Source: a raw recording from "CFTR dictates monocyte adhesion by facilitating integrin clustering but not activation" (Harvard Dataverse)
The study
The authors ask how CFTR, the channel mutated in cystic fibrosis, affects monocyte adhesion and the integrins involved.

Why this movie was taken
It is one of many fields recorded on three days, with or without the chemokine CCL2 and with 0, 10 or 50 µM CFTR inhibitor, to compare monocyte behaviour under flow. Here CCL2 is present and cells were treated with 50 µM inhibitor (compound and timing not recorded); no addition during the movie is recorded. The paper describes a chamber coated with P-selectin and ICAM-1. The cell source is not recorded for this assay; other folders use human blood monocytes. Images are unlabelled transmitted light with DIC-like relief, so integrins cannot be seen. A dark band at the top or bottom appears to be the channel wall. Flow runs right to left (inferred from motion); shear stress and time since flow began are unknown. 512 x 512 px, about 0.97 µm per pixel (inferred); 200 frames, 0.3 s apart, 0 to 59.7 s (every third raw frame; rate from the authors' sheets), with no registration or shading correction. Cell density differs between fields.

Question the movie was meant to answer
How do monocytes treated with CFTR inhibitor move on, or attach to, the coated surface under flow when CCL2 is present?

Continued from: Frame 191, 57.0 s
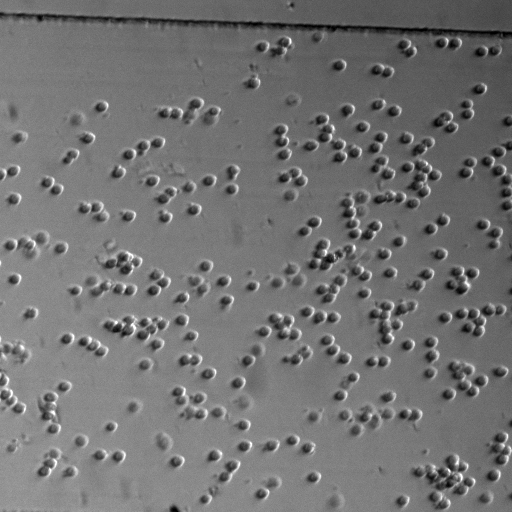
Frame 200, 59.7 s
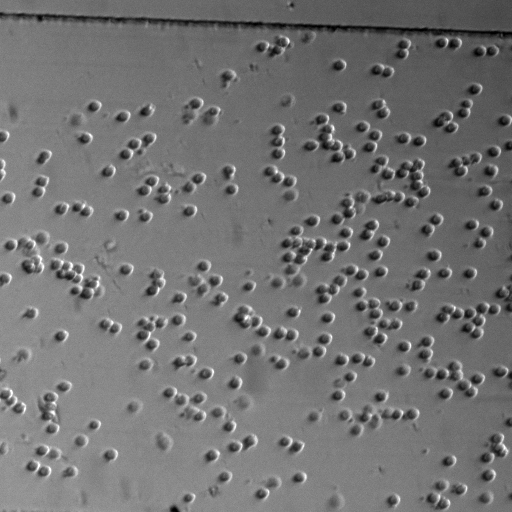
Adhesion to the surface gives way under the largest mass yet. The aggregate low upstream blurs into motion by 57.6 s and is gone by 57.9 s, exposing a few slow cells and at least one that has not shifted. Drag on so many cells probably broke their few P-selectin–PSGL-1 bonds almost together. Mid-field, a small clump leaves a raft, moves about 50 µm, slows beside pale, fixed cells from 57.9 to 58.8 s, then pulls away while those cells stay.

Near the wall, two isolated cells differ. A rough-surfaced one barely moves until 58.8 s, then slides about 20 µm without a collision; another stays put, as does the fixed pair.

Most singles still roll at about 1–5 µm/s. Over the minute, treated cells roll, release and rebind, while about a third of tracked cells are held and round at any time. Most of these were held from the start, but several rollers were followed into arrest that has now lasted about 25–40 s, against a neighbour near the wall and alone at the upstream edge. Others stopped for 12 s or more and then let go. This is consistent with integrin–ICAM-1 binding that is sometimes reversible, but without matched fields it cannot be attributed to CFTR inhibition.

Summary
Monocytes probably roll here on rapidly cycling P-selectin–PSGL-1 bonds; chemokine-activated integrins can then hold a cell on ICAM-1. From 0 to 59.7 s most single cells roll at about 1–6 µm/s (median 2–3), while about a third of tracked cells stay in place and round. Singles also release and rebind without a visible partner, as at 26.7–27.0 s. Aggregates surge, slow among rolling or held cells, and shed slow rollers (14–17, 36, 47–50 s). Their drag probably outruns the few bonds carrying them; the largest mass is swept away at 57.6–57.9 s. More cells occupy the surface at the end, especially upstream.

Several rollers were followed into arrest. A mid-field cell slows from 5–6 µm/s to a stop by about 21 s; a wall-side cell lodges against a held neighbour at 21.0 s; and a cell at the upstream edge, with none within about 20 µm, brakes from 3.4 to 0.1 µm/s between 26 and 32 s. They stay to the end. Some stops reverse: one ends after 12 s, and another apparently after about 25 s.

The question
Partly answered. With inhibitor and CCL2 present, monocytes mainly roll, release and rebind, yet a substantial minority hold, and some make the transition from rolling to arrest (21, 26–32 s). Passing aggregates do not displace many held cells (14.1, 51.9 s). Other fields from the same day suggest that CCL2 matters: 28–32% of tracked cells were held here and over half in another treated CCL2 field, against 9–16% in one untreated and one inhibitor-treated field without CCL2. Stops of at least 12 s by moving cells numbered 23 of 198 here and 3 of 96 in the other CCL2 field, but 2 of 281 and 0 of 386 without CCL2. Each condition has only one or two fields, and cell density and time under flow differ. No CCL2 field without inhibitor was available for comparison, so whether the inhibitor weakened the response to CCL2 is unknown, and integrin state cannot be seen.

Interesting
1. Arrest can be gradual. The upstream-edge cell took several seconds to stop, and near the wall apparently one cell creeps only about 9 µm from 20.1 to 59.7 s, roughly 0.2 µm/s. Integrins may be recruited progressively: in neutrophils on P-selectin, β2-integrin activation begins near ligated PSGL-1 in under a second and spreads over the cell within a minute (PMC9692129). Many selectin bonds could also slow a cell. Confidence: high in the motion, low in the cause. LFA-1 or Mac-1 blockade during continuous tracking would test it.

2. Incoming cells brake on rolling cells and form chains and rafts that grow and break up. L-selectin–PSGL-1 bonds can do this: mouse neutrophils with longer-lived L-selectin bonds roll as unstable clusters (PMC5437312). Shelter from flow or pre-existing clumps could too. Confidence: high for braking, low for the molecule. Test L-selectin blockade, filtered single-cell suspensions and reduced cell density.

3. Several pale cells remain fixed throughout (for example at 0.0 and 59.7 s). Low relief could mean flattening, hence stronger adhesion, or simply a different focal plane; some other pale cells moved. Confidence: high that they stay, low for flattening. Focal stacks or interference reflection, then a stepwise shear increase with integrin blockade, would distinguish these.

